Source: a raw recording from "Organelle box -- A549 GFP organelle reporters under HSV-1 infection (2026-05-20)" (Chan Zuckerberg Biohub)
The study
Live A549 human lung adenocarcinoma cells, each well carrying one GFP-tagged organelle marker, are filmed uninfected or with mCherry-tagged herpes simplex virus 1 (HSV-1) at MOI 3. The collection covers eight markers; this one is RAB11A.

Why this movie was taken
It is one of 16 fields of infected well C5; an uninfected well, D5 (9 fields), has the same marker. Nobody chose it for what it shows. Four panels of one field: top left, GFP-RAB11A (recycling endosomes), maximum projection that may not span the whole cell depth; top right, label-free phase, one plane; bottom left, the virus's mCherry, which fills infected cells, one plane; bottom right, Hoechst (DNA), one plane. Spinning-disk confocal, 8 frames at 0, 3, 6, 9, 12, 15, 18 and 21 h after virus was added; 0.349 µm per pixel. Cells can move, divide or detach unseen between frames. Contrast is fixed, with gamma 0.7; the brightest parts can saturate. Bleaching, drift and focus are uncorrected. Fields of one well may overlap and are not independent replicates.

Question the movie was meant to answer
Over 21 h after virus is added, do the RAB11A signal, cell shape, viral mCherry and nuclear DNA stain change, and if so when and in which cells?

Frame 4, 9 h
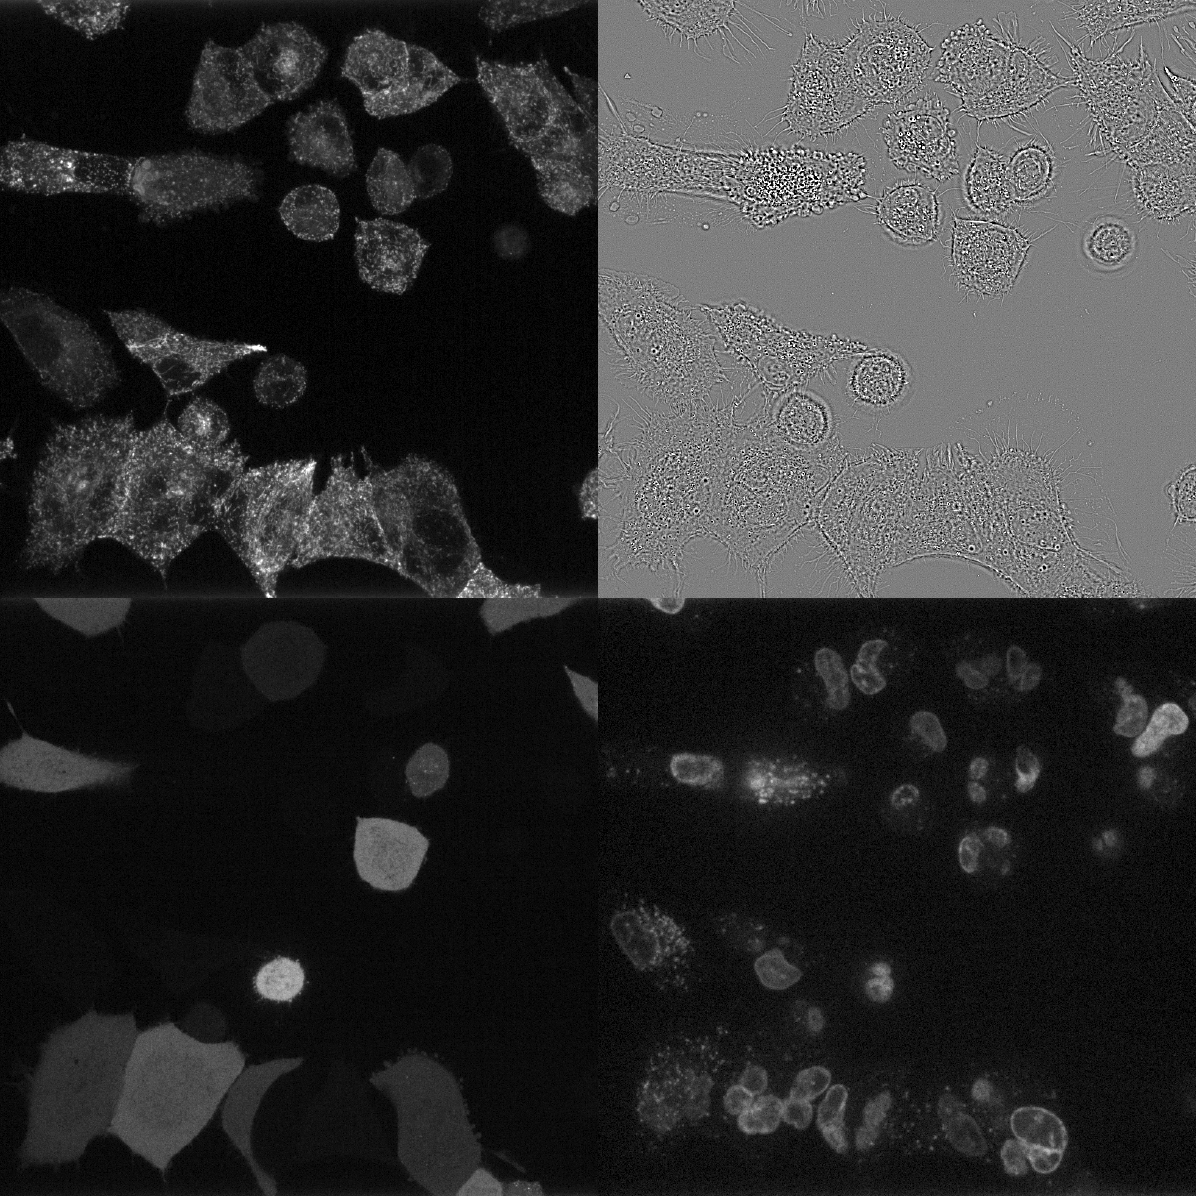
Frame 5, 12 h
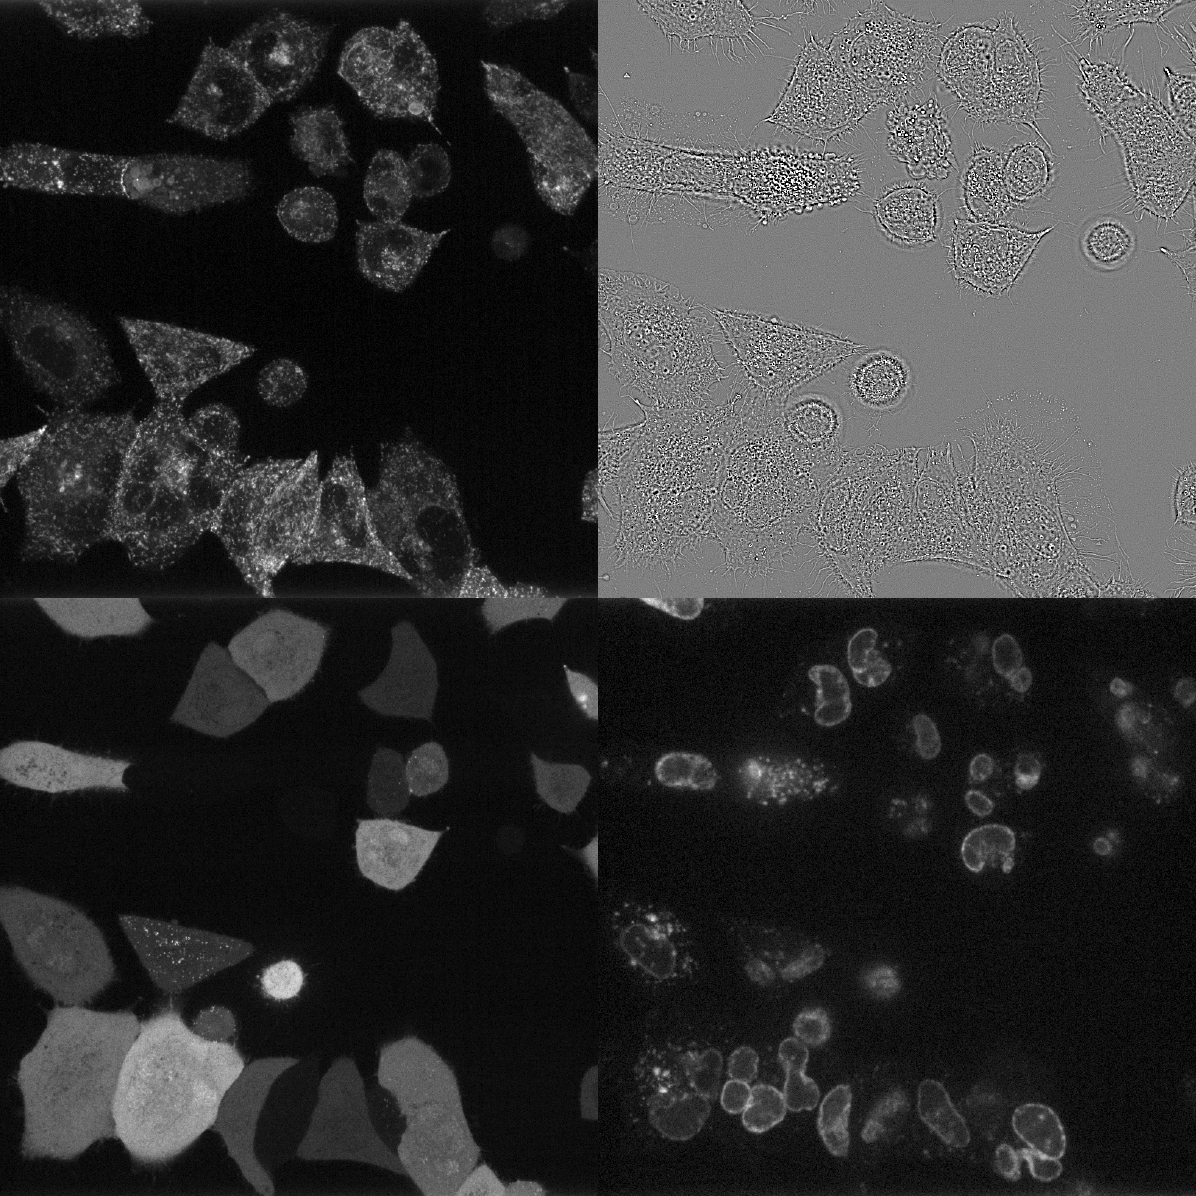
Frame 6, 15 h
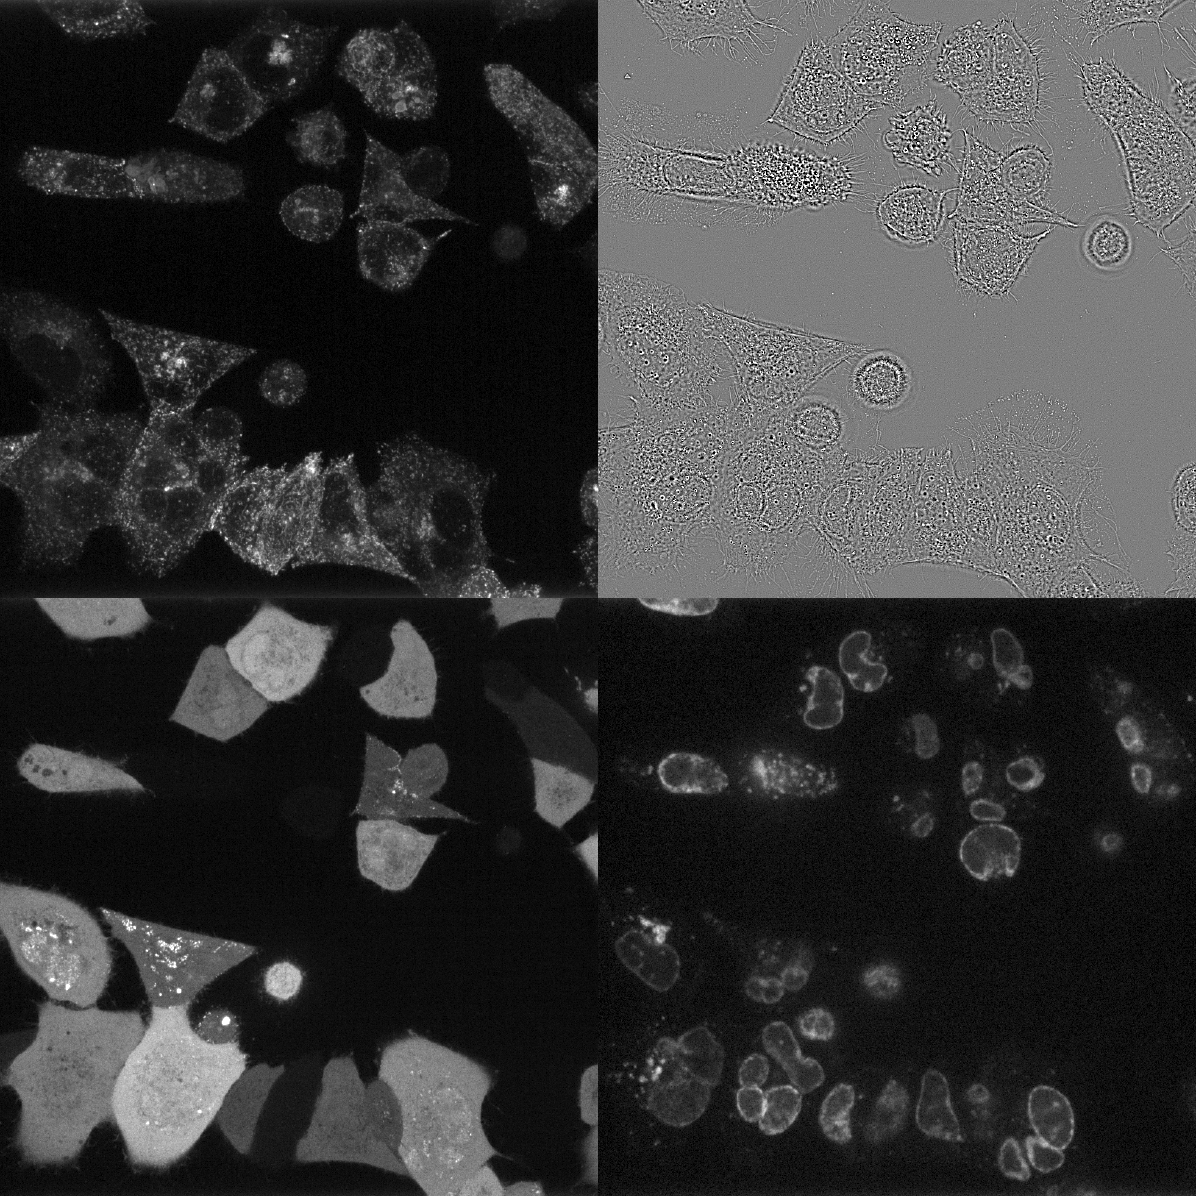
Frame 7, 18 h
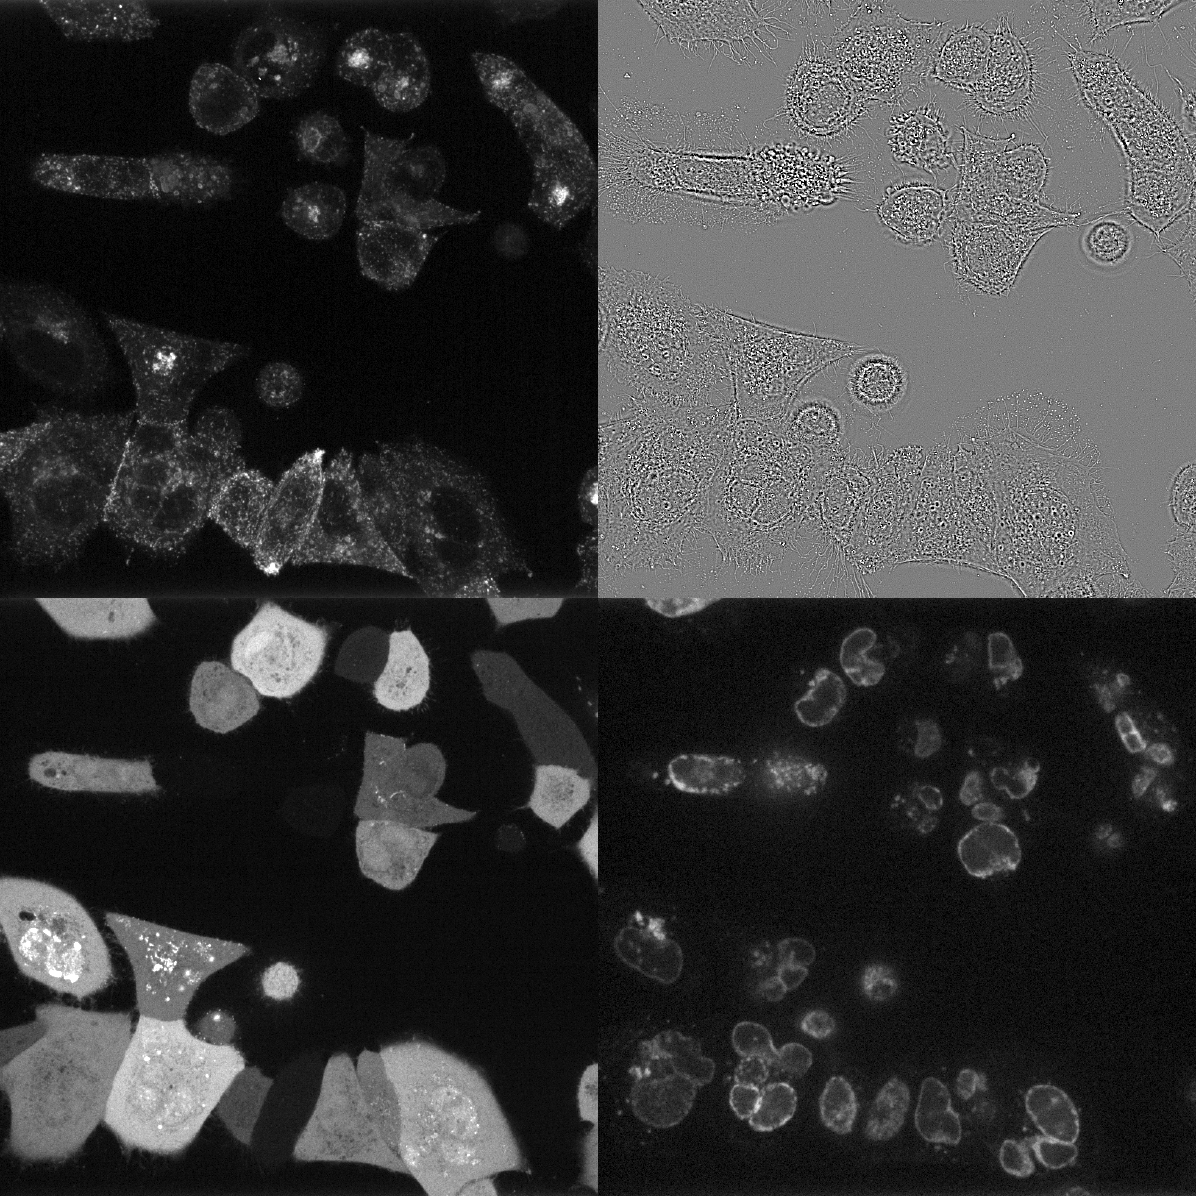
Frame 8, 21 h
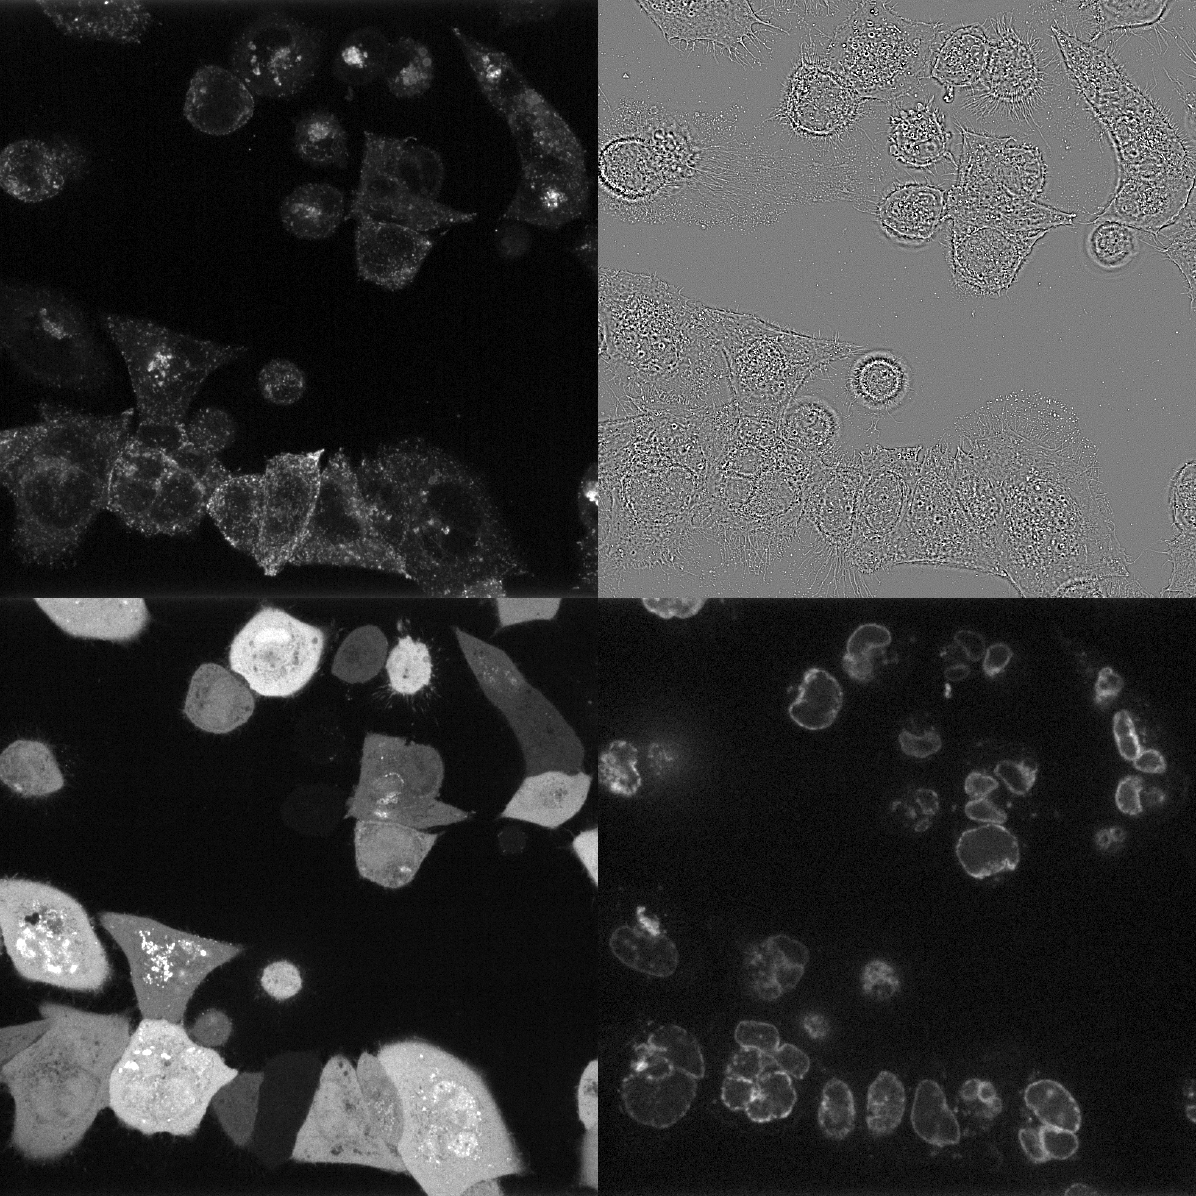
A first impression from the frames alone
MCherry appears as cytoplasmic puncta before it fills the cell, the reverse of its neighbours. Seen: at 12 h the triangular cell has many bright mCherry puncta over a faint fill. The fill then rises while the puncta become coarser and cluster by 21 h. The strongly filled neighbour was almost smooth at 9-12 h and gained bodies only later, so body number does not simply follow total mCherry. Inference: this cell may first have taken up viral protein, particles or debris into endosomes or lysosomes and expressed viral genes afterwards. Alternatively, an early imbalance in viral assembly could give puncta first. Three-hour sampling could have missed an earlier smooth phase.

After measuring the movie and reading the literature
Viral red specks crowd a few weakly lit cells
A few herpes-infected lung cells show bright specks of the virus's red protein while the rest of the cell is still dim, but the cell singled out already had a faint smooth glow three hours before any specks could be seen in it.

The proposed order is contradicted in the very cell that suggested it. The triangular cell above the lower island does look unusual at 12 h: dozens of bright mCherry puncta over a weak cytoplasmic fill, while the strongest cell below was smooth at a higher level. But at 9 h its outline already holds a faint even glow, 16.6 against 9.5 in the adjacent gap, absent at 6 h, and no spots. Puncta scaled to that fill would have given about five detections. Fill was therefore seen first. The limits are one focal plane, three-hour steps and no sensitivity to puncta at half the later ratio.

The reader was right that bodies do not follow total mCherry: about half of cell regions at matched fill have none, and the triangle ranks second of 32 at 12 h. Uninfected fields have no spots in 16 frames. All three other infected fields of the same well contain similar cells.

Across seven hand-picked punctate cells, fill was seen first in three, spots and faint fill appeared together in four, and none had puncta with certainly no fill. Among 29 low-fill cells, 24 had at most one spot, so bright puncta at onset are the exception.

Two cells keep the uptake idea alive. In C5_8 cell A had no measurable fill at 12 h and seven spots over a barely detectable fill at 15 h; fill then rose about fifty-fold while the brightest spot stayed level. In C5_6 cell B had spots to 120 over a fill of about 5-7. A third cell's puncta line a junction with a brighter neighbour. Against uptake, contact with brighter neighbours did not predict puncta.

For the triangle I favour its own mCherry reaching acidic vesicles, where mCherry persists (PMC3931630), at about 55%. This mechanism is untested: RAB11A overlap is weak and inconsistent, and no lysosome or capsid label is present.

The record has no paper and says only that mCherry fills cells. Vesicular transfer of a cytosolic fluorescent protein between neighbours is known (PMC3946293), as is transfer of influenza protein between A549 cells (PMC8074074). What remains is a small descriptive case in one well. Mixing mCherry-infected donors with recipients that cannot express it, imaged every ten minutes in stacks, would settle the source.

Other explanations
1. Own mCherry sorted or aggregating (55% for the triangle). For: fill seen first in 3 of 7 punctate cells; puncta grow with fill in the triangle and B; late bodies in strong cells. Against: flat spot brightness in A while fill rises about fifty-fold; most equally filled cells have no spots.
2. Uptake (35% triangle; about 40% for at least one of A, B, C). Against: no neighbour-contact effect; 24 of 29 low-fill cells lack puncta; 0 of 7 shows puncta with certainly no fill; an unfilled, probably moribund body touching a filled cell shows only dim specks.
3. Viral assembly bodies or particle-associated mCherry (10%): construct unnamed; record says the signal fills cells.
4. Artefact (under 3% for the 12 h puncta): movies show single mCherry planes, not a projection or time average, so puncta are not made by projection. Resizing and 8-bit gamma quantise faint levels (steps about 1.4 near background), so I rechecked A and B with spot-masked means. A single plane and 3 h sampling could hide earlier puncta, making an apparent fill-first order, or an earlier fill, making apparent simultaneity. Glare as the 9 h glow is unlikely: the glow follows the cell outline and the adjacent gap is at background.

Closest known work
Nearest opened: PMC3946293 (passages): endothelial cells take up neighbours' junctional and cytosolic proteins, including EGFP, by trans-endocytosis. Same: a cytosolic fluorescent protein arriving in vesicles. Differs: cadherin-driven, endothelial, no virus.
PMC8074074 (passages): influenza-infected MDCK and A549 cells pass membrane and viral nucleoprotein to recipients; same A549 cells, other virus, mainly stained.
PMC3931630 (passages): mCherry resists acid quenching and persists in lysosomes; supports rival 1; no infection.
PMC9241892 (passages): fluorescent alphaherpesvirus capsid puncta entering, or held at the edge of, infected cells; capsid fusions, not a filling reporter.
PMC4810564 and PMC6401484: abstracts in search results only.
Left as new, if anything: the description of puncta against fill at onset in single HSV-1-infected cells; I found none in 10 or fewer searches of open papers.

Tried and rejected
Neighbour contact as predictor: no difference, but crude segmentation and glare halos. Spots in unfilled cells: 1-2 spots in tiny late areas, too few to test uptake. Late onset as predictor: 3 of 8 against 2 of 21, not significant. Specks at 0-3 h in infected fields (up to 11 per frame, 0 in controls) may be inoculum or debris; not pursued. RAB11A, Hoechst, phase colocalisation: weak or none. My first estimate of 46x for cell A used quantised medians; replaced by masked means and called ill-determined. Fixed-threshold spot counts in A at 18-21 h are inflated by fill noise and not used. A check printed nothing and was rerun as 15 and 16.

